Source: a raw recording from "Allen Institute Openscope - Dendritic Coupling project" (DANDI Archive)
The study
Awake head-fixed mice, free to run on a wheel, watch a screen while a dual-beam two-photon mesoscope records two depths of a visual cortical area. Mice were habituated to Gabor sequences and natural movies, whose patterns were violated in later sessions. The collection was made to ask whether coupling between apical dendrites and cell bodies depends on how well visual input matches predictions.

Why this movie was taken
It is one excerpt of many, not chosen for its content, and may be uneventful. Male mouse 635489 (Cux2-CreERT2;Camk2a-tTA;Ai93, 160 days), anteromedial visual area; GCaMP6f in layer 2/3 pyramidal neurons, brighter when calcium rises. Left: 64 µm, aimed at apical dendrites (may include upper somata). Right: 181 µm, aimed at cell bodies. A bright cell can ghost at the same spot in the other panel. 160 frames, 0 to 50.18 s; 3 raw frames (9.5 Hz) averaged per frame; motion-corrected, denoised; fixed contrast set separately per panel; scale not recorded. Movies: 'Touch of Evil' reversed 0.7-9.7 s, forward then reversed 10.7-19.7 s; 'flower' reversed then forward 20.7-29.8 s; 'worms' forward 30.8-39.8 s; 'flower' forward then reversed 40.8-49.8 s; blank between. Recorded running speed 0 throughout.

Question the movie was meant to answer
Which structures in each plane change brightness, when relative to the movies and blanks, and do the two planes change together?

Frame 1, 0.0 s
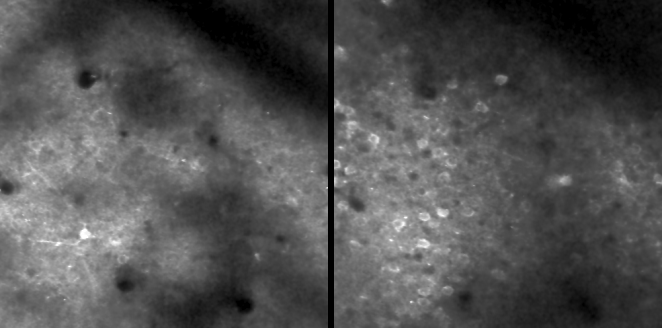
Layer 2/3 pyramidal neurons of the anteromedial visual area are being filmed at two depths. Their somata collect basal and local input, while apical branches rising toward the surface collect largely feedback and long-range input. Spikes open voltage-gated calcium channels, and GCaMP6f brightens within tens to hundreds of milliseconds and fades over roughly a second; in dendrites, back-propagating spikes, synaptic input and local regenerative events can all add calcium. The experiment asks whether these compartments rise together as natural movies play forward or reversed.

At 181 µm, many somata appear as rings because the sensor fills the cytoplasm but is largely excluded from the nucleus. The round dark gaps between them are probably unlabelled cells, nuclei or small vessels. At 64 µm, a diffuse mesh of fine dendrites and axons dominates, with one bright, soma-like body beside a thin process, probably an upper layer 2 neuron. Larger dark holes fit penetrating vessels, and the dark diagonal band crossing both depths fits the shadow of a surface vessel.

The mouse is stationary and the screen still blank, so this is a baseline. Some somata outshine their neighbours, but one frame cannot separate recent spiking from high expression or good focus.

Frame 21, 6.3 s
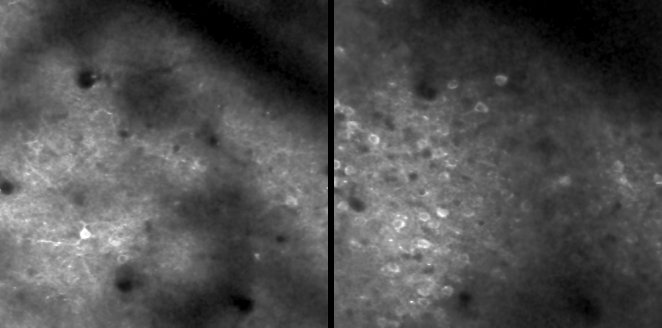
During the first six seconds of reversed 'Touch of Evil', a few layer 2/3 neurons change activity at different times, while most keep a steady glow. At 181 µm, the isolated bright soma in the dim region was already elevated during the blank. It fades over about four seconds, slower than GCaMP6f clears after a brief burst, so its firing probably tapered off. In the crowded soma cluster, one ring-shaped cell brightens at 0.9–1.3 s, just after movie onset. A neighbour saturates at 2.8 s together with two smaller, separated deep cells, and all are dim again by 3.5 s. Such timing fits selectivity for different scenes, but one presentation cannot exclude spontaneous firing.

At 64 µm, two short processes, one near a vessel and one beyond the persistently bright cell, flash in the same 2.8 s frame and clear within about 0.6 s, suggesting brief calcium rises in separate branches. They peak with the second soma, the first sign that the depths can rise together, but nothing shows that they belong to the same cells. The soma-like body and its process stay bright, suggesting strong sensor expression or sustained calcium, although display clipping could hide transients.

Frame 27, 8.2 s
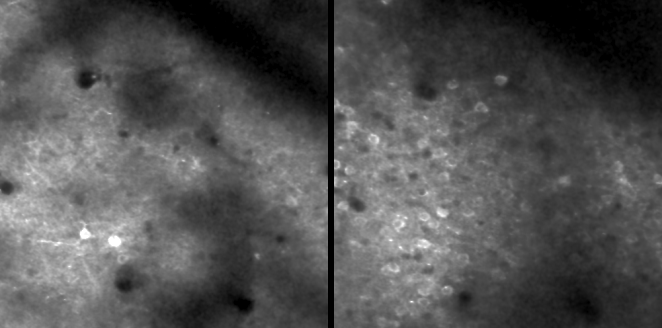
An upper layer 2 neuron abruptly fires at about 8 s, late in reversed 'Touch of Evil'. At 64 µm, the soma beside the persistently bright cell is a faint, patchy ring through 7.9 s, then glows as a filled disc at 8.2 s. A rise within one averaged frame, about 0.3 s, fits GCaMP6f reporting calcium entry during a burst of spikes. The filled centre probably reflects display clipping and out-of-focus cytoplasm rather than nuclear sensor.

The burst rides on a broader event: the diffuse mesh of dendrites and axons brightens by roughly 6–7% at both depths in the same frame. In visual cortex such neuropil signals sum many axons and dendrites and are coherent over hundreds of micrometres (PMC5519560), so shared input to the area is a likely cause, although the two depths may also share some stray light.

No branch visibly belongs to the firing soma, and no matching deep soma flashes, so this does not itself show dendrite-soma coupling. A scene-driven response is possible, but so is spontaneous population activity.

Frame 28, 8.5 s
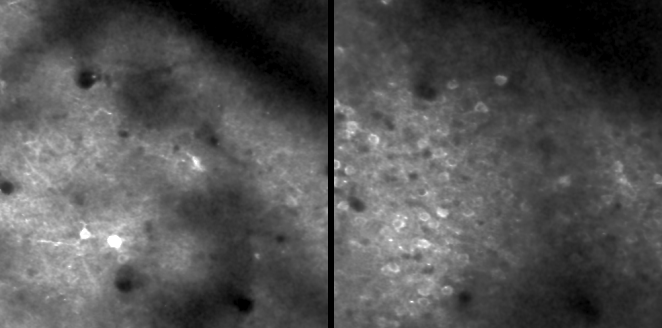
A second structure at the dendritic depth now takes up calcium, about a third of a second after the upper layer 2 neuron began firing. At 64 µm, far across the field from that neuron, a patchy spot at 8.2 s becomes a bright, spindle-shaped body by 8.5 s, with a thin process tapering from its upper end. The shape fits a thick apical dendrite or branch point crossing the plane obliquely, though a small upper soma is possible. A back-propagating burst or a local dendritic event could produce this rise, and brightness alone cannot separate them.

The first neuron still glows, its saturated disc slightly wider, so its calcium is probably still climbing or holding. The near-coincidence could reflect a shared scene or chance. At 181 µm, no soma brightens at the matching spot or clearly elsewhere, so this event has no visible deeper partner; its parent soma may lie between the planes or outside the field.

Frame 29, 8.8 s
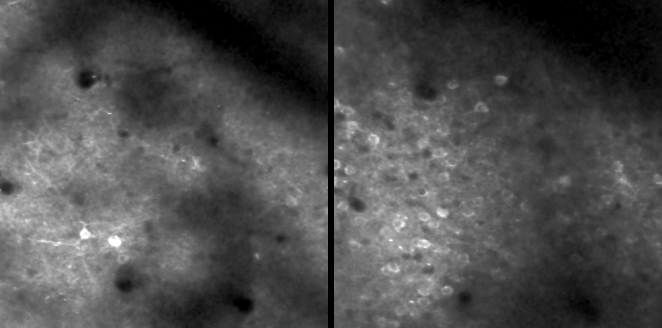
The broad calcium event ends abruptly: the spindle-shaped structure and the diffuse neuropil fall together, while the upper layer 2 neuron is only starting to recover. At 64 µm, the spindle drops from a bright body to a thin, patchy, branched remnant within one averaged frame, about 0.3 s, losing roughly three quarters of its excess. The surrounding mesh goes from about 8% above its usual level to 2% below, and the deep neuropil falls from 5% above to 1% below. Nothing shifts sideways and the dark vessels do not change, so the fall fits the end of a brief volley of shared activity, although a small change in focus cannot be ruled out.

Such a quick fall in the spindle suggests a brief calcium entry, perhaps a few spikes or one local event. Thin dendrites often clear calcium faster than somata because they have more membrane per volume, which favours a dendrite or branch point, though a small soma after weak firing remains possible.

The firing neuron's disc shrinks and its lower part regains some texture, so calcium is now falling from a peak near 8.5 s. Its slower decline fits a larger load, although clipping hides the true peak. No individual deep soma joins the rise or fall.

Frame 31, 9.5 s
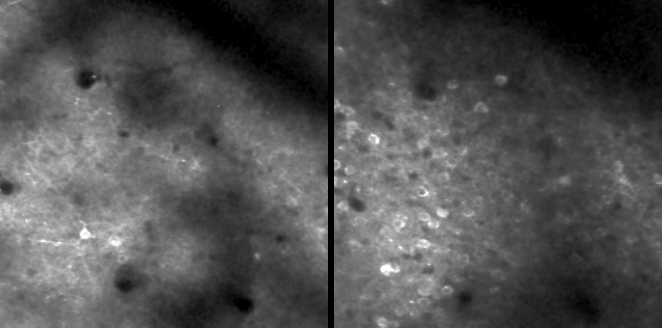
Several layer 2/3 somata now fire almost together, the largest multi-cell event at 181 µm so far. They hold steady through 9.2 s, then at least four brighten by 9.5 s: one of a touching pair low in the cluster fills in strongly, while separate ring-shaped cells brighten around their cytoplasm. Most neighbouring somata stay unchanged, so a focus or illumination shift is unlikely. Such a rise fits calcium entry during short bursts, with the largest probably in the filled cell. Shared drive from the closing scene of reversed 'Touch of Evil', or from local recurrent input, could recruit them; a spontaneous population event is also possible. The rise begins before the screen blanks at 9.7 s, so it is probably not an offset response.

The neuropil surges again at both depths, by about 4–6%, so the somata fire within a shared upswing rather than alone. At 64 µm a small patch near the field's edge flashes in the same frame, far from the deep cells, and the upper layer 2 neuron has almost recovered. The depths therefore share a moment of activity, but no dendrite can be tied to a firing soma.

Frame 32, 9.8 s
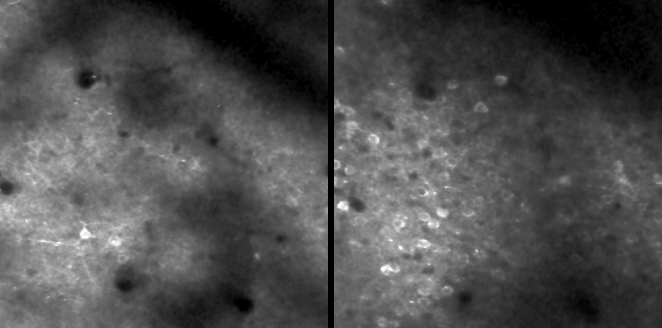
The group event in the deeper layer 2/3 cells is already breaking up as a different neuron takes over. At 181 µm, a soma beside a dark, vessel-like gap, only faint at 9.5 s, becomes one of the brightest cells by 9.8 s, consistent with calcium entry during a spike burst. Meanwhile, two ring-shaped cells that had just brightened dim, and the strongly filled cell of the touching pair loses some of its glow, so their bursts were probably brief. Opposite changes in intermingled cells argue against a focus or illumination shift.

The diffuse neuropil falls with the dimming cells, by about 6% at 64 µm and 5% at 181 µm within 0.3 s, so the shared upswing has ended at both depths and the new burst runs against it. The persistently bright cell and its process hold steady, and no shallow branch visibly partners the new soma.

The screen blanked at 9.7 s, so the new burst could be an offset response, a delayed response to the last scene, or spontaneous firing; averaging over about 0.3 s blurs that order.

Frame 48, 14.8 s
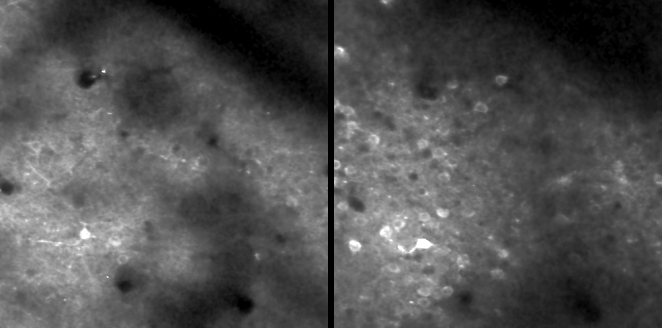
Activity passes between different deep layer 2/3 neurons, and two cells at the field's edge now rise together with shallow processes. At 181 µm, the soma beside the vessel holds its burst through 10.7 s and fades by 11.4 s. A soma cut by the field's edge peaks at 11.4 s, a ring-shaped and a spindle-shaped soma in the dim region near 11.7 s, and a second edge soma with a long, beaded process at 13.3–13.6 s.

At 64 µm, a process in the corner flashes at 11.0–11.7 s with the first edge soma. No deep signal lies beneath it, so it is not a ghost. A short beaded process near the second edge soma flashes at 13.3–13.6 s, while the corner process stays silent. It clears faster than that soma, which argues against a pure ghost. Each could be its partner's apical dendrite, although continuity is unseen.

In the dense cluster, one soma brightens at 13.9 s, dips, then saturates at 14.8–15.1 s with its curved, beaded process, suggesting repeated bursts that probably invade a basal dendrite. A neighbour bright at 10.7 s fires again at 14.8 s, alongside another soma. Forward 'Touch of Evil' starts at 10.7 s and may drive this sequence, but spontaneous firing is possible.

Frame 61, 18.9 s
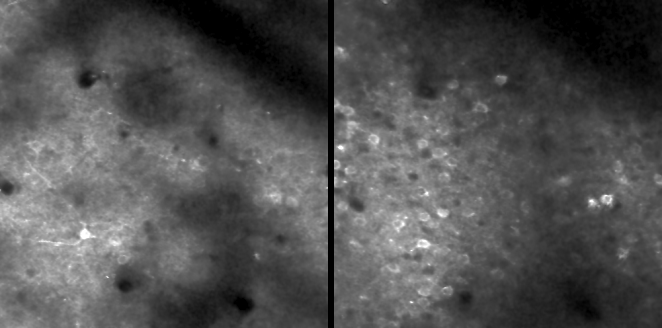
The group burst among deep layer 2/3 neurons subsides, and activity passes to cells elsewhere. At 181 µm, the two companion somata lose most of their glow by 15.5 s. The soma with the beaded process stays saturated then but shows a darker centre by 17.0 s and remains slightly elevated at 18.9 s. Its distal process dims first, fitting faster dendritic clearance, although some continued spiking may sustain the soma.

Other neurons then take turns: ring-shaped cells brighten at 16.1–16.4 s, a compact structure at the cluster's edge flashes at 17.0 s and is nearly gone by 17.7 s, and two adjacent cells in the dim region, inconspicuous at 18.3 s, rise by 18.6 s and saturate by 18.9 s. The pair may share visual drive or local input, but spontaneous co-firing is possible.

At 64 µm, a ring-shaped, soma-like body brightens strongly over one of that pair from 18.6 s. The other partner, equally bright, leaves only a faint shallow glow of about one eighth its strength. Ghosting alone therefore cannot explain the body; an upper soma or thick dendrite is probably active with the deep pair. The spot beside the vessel fades by 16.1 s without a clear deeper counterpart.

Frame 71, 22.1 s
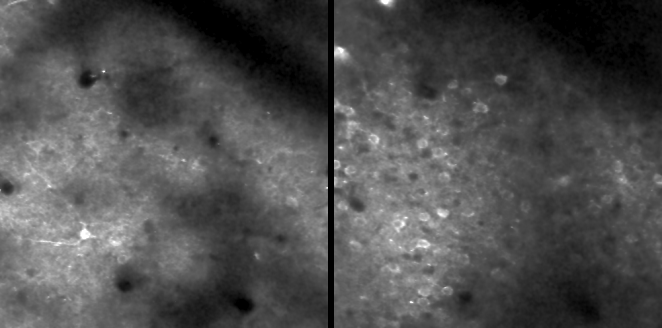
Two deep layer 2/3 structures at the field's edge, probably somata cut by the border, produce the strongest calcium rise so far, and a shallow process rises with each. At 181 µm both are modest at 19.6 s, bright by 19.9 s and saturated by 20.2 s, so they started near the 19.7 s blank and before 'flower' at 20.7 s. An offset response, a delayed response to the last scene, or spontaneous bursting could explain this, but not 'flower'. The beaded process leading from one toward the cluster peaks at 20.2 s and is nearly gone by 20.8 s while the somata stay bright, fitting a basal dendrite invaded by back-propagating spikes and clearing faster.

At 64 µm, the corner process that flashed at 11.4 s brightens again at 19.9–20.5 s, and the short beaded process of 13.6 s peaks at 20.2 s. Repeated pairing strengthens a dendritic link, though continuity is not visible. The glow directly over the first edge soma fades in proportion to it and is probably a ghost.

The shallow soma-like body over the earlier pair peaks at 19.3 s, after the deep cells, and outlasts them beyond 20 s, again unlike a ghost. The pair fades by 19.9 s. Both edge somata remain elevated at 22.1 s.

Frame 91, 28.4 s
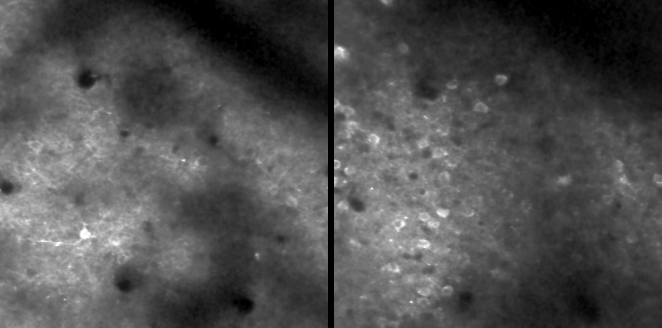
The strongly active deep layer 2/3 somata at the field's edge fire again during 'flower', then recover separately. At 181 µm both rise again at 22.4–22.7 s, and the beaded process reappears along its length. By 24.3 s they are dimming and the process is almost at background, which supports back-propagating spikes in a basal dendrite. This burst falls within the movie, but since the first began before it, lingering excitability is as plausible as scene drive.

At 64 µm, the corner process and the short beaded process rise again with this second burst. At 26.8 s the edge soma with the beaded process fires once more; the short shallow process flashes in the same frame, while the corner process stays silent and the other edge soma keeps fading. Shallow branches that follow different somata make apical links more plausible than a shared artefact, though continuity remains unseen.

Other cells fire briefly between these bursts: two in the dim region near 23.5 s, and a soma low in the cluster that peaks at 24.6 s and is nearly gone by 26.2 s. Separated somata then peak at 27.1–27.5 s and fade by 28.4 s, suggesting brief bursts under shared drive or by chance, without clear shallow partners.

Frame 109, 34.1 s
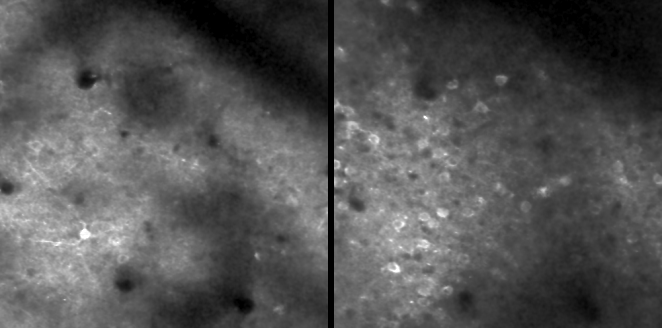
Layer 2/3 activity rises briefly at both depths, then passes through a series of deeper neurons as forward 'worms' begins. At 29.0–29.4 s, before 'flower' ends, a compact, soma-like structure brightens at 64 µm, as does a spot on the persistently bright cell's process. At 181 µm, a soma beside a vessel and two beaded neurites brighten too. All are faint again by 30.3 s. Their positions do not match, which argues against ghosting, but simultaneity could mean shared drive rather than dendrite-soma coupling.

The neuropil then rises at both depths, by about 6% shallow and 4% deep at 30.6–30.9 s. The rise starts in the blank before 'worms' appears at 30.8 s, so it cannot be purely a visual onset response. The shallow neuron beside the persistently bright cell brightens faintly, and a deep soma peaks at 30.9 s.

A ring-shaped soma follows at 31.2–31.6 s. By 32.2 s it has faded; an adjacent soma and the process running from it toward the first are bright, as is an isolated soma that flares again at 33.1 s. A low cluster cell is bright by 33.1 s and still at 34.1 s, when a compact spot flashes higher up and the neuropil rises again at both depths. This turnover fits scene-selective bursts, though spontaneous firing remains possible.

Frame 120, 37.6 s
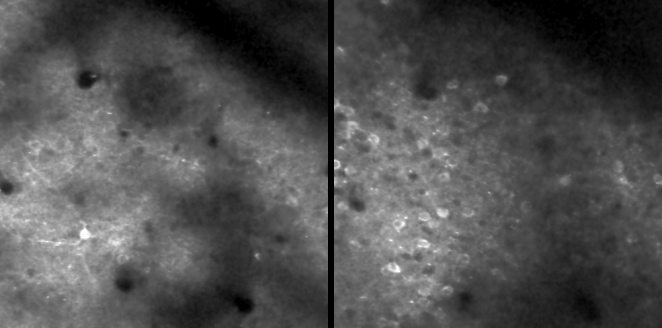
The touching pair of deep layer 2/3 neurons low in the cluster now dominates, firing for over a second of continuous 'worms'. At 181 µm only one partner is clearly bright at 34.1 s; the other joins at 34.4 s and both are very bright by 34.7 s. They then decline unevenly: the smaller partner stays strong through 36.0 s, while the larger brightens slightly again at 36.3 s. This suggests separate spike trains rather than one shared signal, and both are mostly recovered by 37.6 s.

Other cells join only briefly. At 34.4 s a soma high in the cluster saturates with the process running toward its neighbour, probably the same cell and process active at 32.2 s. Another soma flashes at 35.3 s and one at the field's edge at 36.9–37.2 s; each fades within about 0.7 s, fitting short bursts. Repeated or staggered firing could follow changing scenes or be spontaneous.

At 64 µm, a small structure near a vessel fades by 34.7 s, as does the deep compact spot, but their positions differ. A faint shallow glow over the high soma rises and falls in constant proportion to it, as a ghost would. The strong somatic bursts have no convincing apical counterpart.

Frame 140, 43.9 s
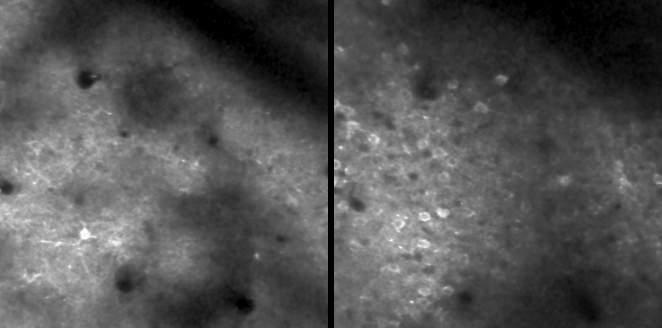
Layer 2/3 goes comparatively quiet as 'worms' ends, then neuropil and scattered cells become active again during 'flower'. At 181 µm, the touching pair has lost most of its excess glow by 38.5 s. At 64 µm two small structures flash briefly, at 37.9 s and at 38.8–39.1 s. The neuropil then sinks to about 4–5% below its usual level at both depths, starting before the 39.8 s blank, so this lull is not an offset response.

Activity returns at 41.3 s, about half a second after 'flower' starts: a soma low in the cluster flares and fades by 42.0 s, and the neuropil rises about 4% shallow and 6% deep. A delayed onset response could do this, but no comparable rise followed most earlier onsets, so chance is as likely.

At 64 µm, a branched process beyond the persistently bright cell, inconspicuous at 42.9 s, becomes bright and beaded at 43.6–43.9 s, while a small patch across the field also brightens. The neuropil rises again at both depths by about 5%. Local synaptic input, a regenerative event or back-propagating spikes could light the branch. No soma lights up at the matching deep positions, so ghosting is unlikely, but the parent cells remain unidentified. One cluster soma begins to fill at 43.9 s.

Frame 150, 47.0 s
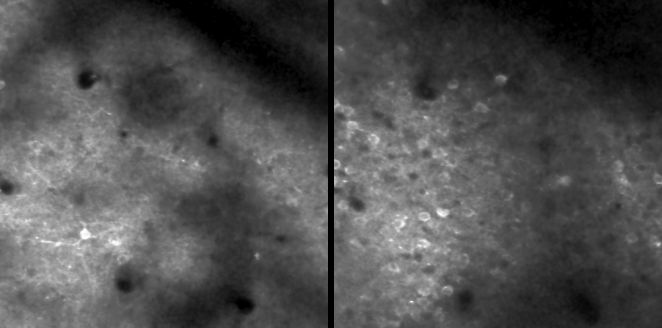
A few deep layer 2/3 neurons fire in turn around the probable switch from forward to reversed 'flower' near 45.3 s, while the neuropil stays a few per cent raised at both depths from 43.6 to 46.7 s. At 181 µm, one cluster soma peaks at 44.2 s, a small cell nearby at 44.8 s, and a third saturates at 45.4–45.8 s, when the soma high in the cluster also flares. The third is still bright at 46.1 s and is recovering by 47.0 s, fitting a longer burst. The differing time courses suggest separate spike trains. The reversal may contribute, but scenes around it repeat, so image content or spontaneous firing is equally possible.

At 64 µm, the branched process fades by 44.8 s, so its calcium rise was brief. A diffuse glow at 45.4–45.8 s lies close to the saturated deep soma and falls roughly with its unclipped rim, so it is probably a ghost. By contrast, the upper layer 2 neuron beside the persistently bright cell, which fired at 8.2 s, brightens again at 46.4–46.7 s without a deep match and has largely recovered by 47.0 s. The rise is weaker than before, fitting fewer spikes. Dendrite-soma coupling remains undemonstrated here.

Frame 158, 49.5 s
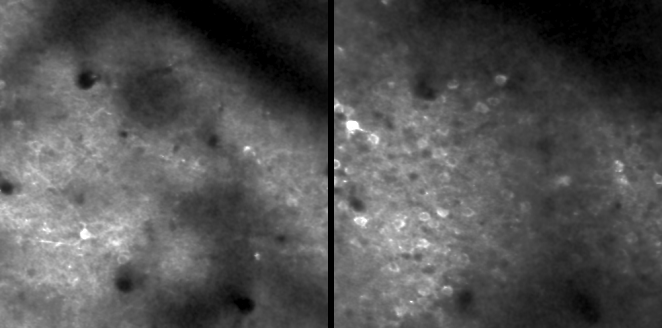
Layer 2/3 lights up broadly at both depths just before reversed 'flower' ends at 49.8 s, after a quieter stretch. At 181 µm, a soma low in the cluster saturates by 48.0 s and has largely faded by 49.2 s, fitting one short burst. Then, between 49.2 and 49.5 s, a soma high in the cluster saturates along with the process toward its ring-shaped neighbour, probably the cell active at 32.2 and 34.4 s. A soma below a vessel and a cell in the dim region also brighten.

At 64 µm, a compact spot, possibly a branch segment or dendrite crossing the plane, brightens in the same frame, as do beads near the persistently bright cell's process and another short branch. No bright soma lies at the compact spot's matching deep position, so ghosting is unlikely. The diffuse neuropil jumps about 7–8% above its usual level at both depths, as it did at 8.2 s.

Many structures rising within 0.3 s fits shared input or a spontaneous population event better than one neuron's dendrite following its soma; without visible continuity, it does not establish dendrite-soma coupling. Because the rise precedes the blank, it is probably not an offset response.

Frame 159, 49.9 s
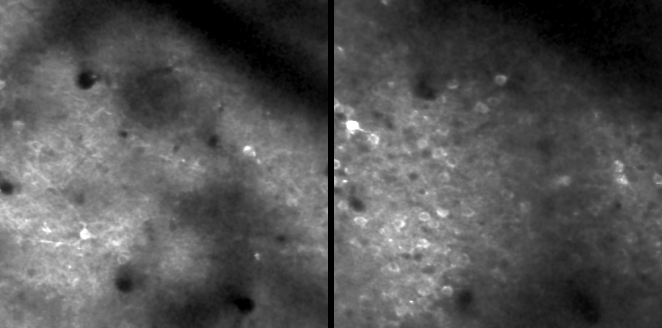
The broad event persists in the neuropil at both depths and the shallow structure keeps gaining calcium, while the deeper cells that rose with it begin to diverge. At 64 µm, the compact spot of 49.5 s expands into a larger, rounded body with a bright cap and a second bright point on its rim. This makes an upper layer 2 soma more likely than a branch segment, though a thick dendrite cut obliquely remains possible. The beads near the persistently bright cell also brighten further, and the diffuse mesh peaks about 9–10% above its usual level at both depths, among the largest such rises of the recording.

At 181 µm, the soma high in the cluster stays saturated and its process is still bright, fitting continued spiking or slow clearance. The soma below the vessel is already dimming, so its burst was probably shorter. A faint shallow glow, present since 49.5 s, matches the saturated soma's position and is probably its ghost.

The screen blanked at 49.8 s, but these rises began earlier, so offset drive did not start them. The two depths rise together as a population, yet coupling between one neuron's dendrite and soma remains undemonstrated.

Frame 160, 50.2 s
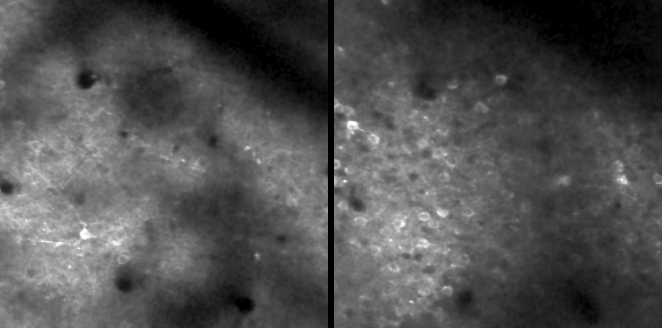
The broad event ends as fast as the one at 8.8 s: the neuropil, the shallow structure and the deep soma all clear calcium within about 0.3 s. The diffuse mesh falls from 9–10% above its usual level to about 2% at both depths. At 64 µm, the rounded body loses about half of its excess signal and shrinks to a small spot and two beads in line with the short process beside it. The beaded remnant weakens the upper-soma reading and makes a dendrite or branch point at least as likely, as with the spindle at 8.8 s, though a small soma after weak firing remains possible.

At 181 µm, the soma high in the cluster becomes a bright ring again and its process dims, so its burst has probably stopped or slowed. It too loses at least half of its excess, so the two structures give no clear difference in clearance, and clipping hides the soma's true peak. The faint shallow glow at its position fades with it, supporting a ghost. One cell in the dim region brightens further, so the decline is not shared by all.

The movie ends with both depths rising and falling together as a population, but with no visible continuity between this dendrite-like structure and any soma.

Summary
Layer 2/3 pyramidal neurons gather local input near their somata and largely feedback and long-range input on apical branches. Spikes admit calcium, which GCaMP6f reports; in dendrites, synaptic input and local regenerative events can add to it. In this stationary mouse, visible somatic activity was sparse and passed between small, changing groups of cells, while the diffuse neuropil rose and fell together at both depths. In this mouse line, population imaging misses most single spikes (PMC8060029), so steady cells were not necessarily silent.

At 64 µm, an upper layer 2 soma fired at 8.2 s and more weakly at 46.4 s, a spindle-shaped structure flashed at 8.5 s, and a soma-like body rose with a deep pair at 18.6–19.3 s. At 181 µm, at least four somata rose by 9.5 s and bursts ran through 10–18.9 s. Two edge somata fired most strongly, at 19.9–20.5 s and 22.4–22.7 s. Bursts passed between cells during 'worms', followed by a lull near 39.5 s. Deep cells fired in turn at 44.2–46.1 s, and structures at both depths rose together at 49.5 s.

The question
The movie answers partly. It shows which structures change: individual somata and some neurites at 181 µm; at 64 µm, a few upper somata, brief dendrite-like structures and short branches; and neuropil in both. Timing relative to stimuli is only suggestive. Bursts occurred during every movie and around some blanks; neuropil rose before 'worms' appeared (30.3–30.6 s), fell before the 39.8 s blank, and rose half a second after 'flower' onset (41.3 s). Single presentations cannot separate scene drive from spontaneous firing.

The planes do change together at the population level: their diffuse signals correlate at about 0.9 without a delay, with surges at 8.2, 9.5, 30.6, 34.1, 43.6–46.7 and 49.5–49.9 s. The same mouse shows similar correlation in a session of blank screen and Gabor patches, so this is not specific to natural movies. Individual structures mostly changed without a partner. Candidate dendrite-soma pairs were seen only at the field's edge; without visible continuity, coupling is suggested there but not shown.

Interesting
1. Two edge somata each had a shallow process that fired with them. The corner process rose with one at 11.4, 20.2 and 22.4 s and stayed silent at 13.3 and 26.8 s, when the other soma and its short process fired. Apical dendrites carrying back-propagating spikes or local events could explain this; in layer 5, most tuft events accompany somatic ones (PMC6974354). The second soma's beaded deep process also cleared faster than the soma, as a basal dendrite might. Moderate confidence; the cells are cut by the border and ghosting may contribute. Test: a z-stack tracing both cells, then faster imaging.

2. Neuropil surged by up to 10% and collapsed within about 0.3 s at both depths (8.2–8.8, 49.5–50.2 s). Shared input or brain state could synchronise many axons and dendrites. High confidence that it occurs; moderate that it is neural, since stray light and small focus changes are shared too. Test: pupil and facial recording, with a calcium-independent label at both depths.

3. Shallow structures swelled into bright bodies, then shrank to thin or beaded remnants in one frame (8.8, 50.2 s). They could be branch points or small somata. Low confidence about identity. Test: z-stacks with a structural label, then blocking NMDA receptors in single cells.

4. One upper soma stayed bright throughout, while its neighbour fired and recovered. It may express excess sensor, have impaired calcium handling or fire tonically. High confidence that it stays bright, low about the cause. Test: unclipped intensities, calcium-independent excitation near 810 nm, targeted recording and histology for nuclear filling.

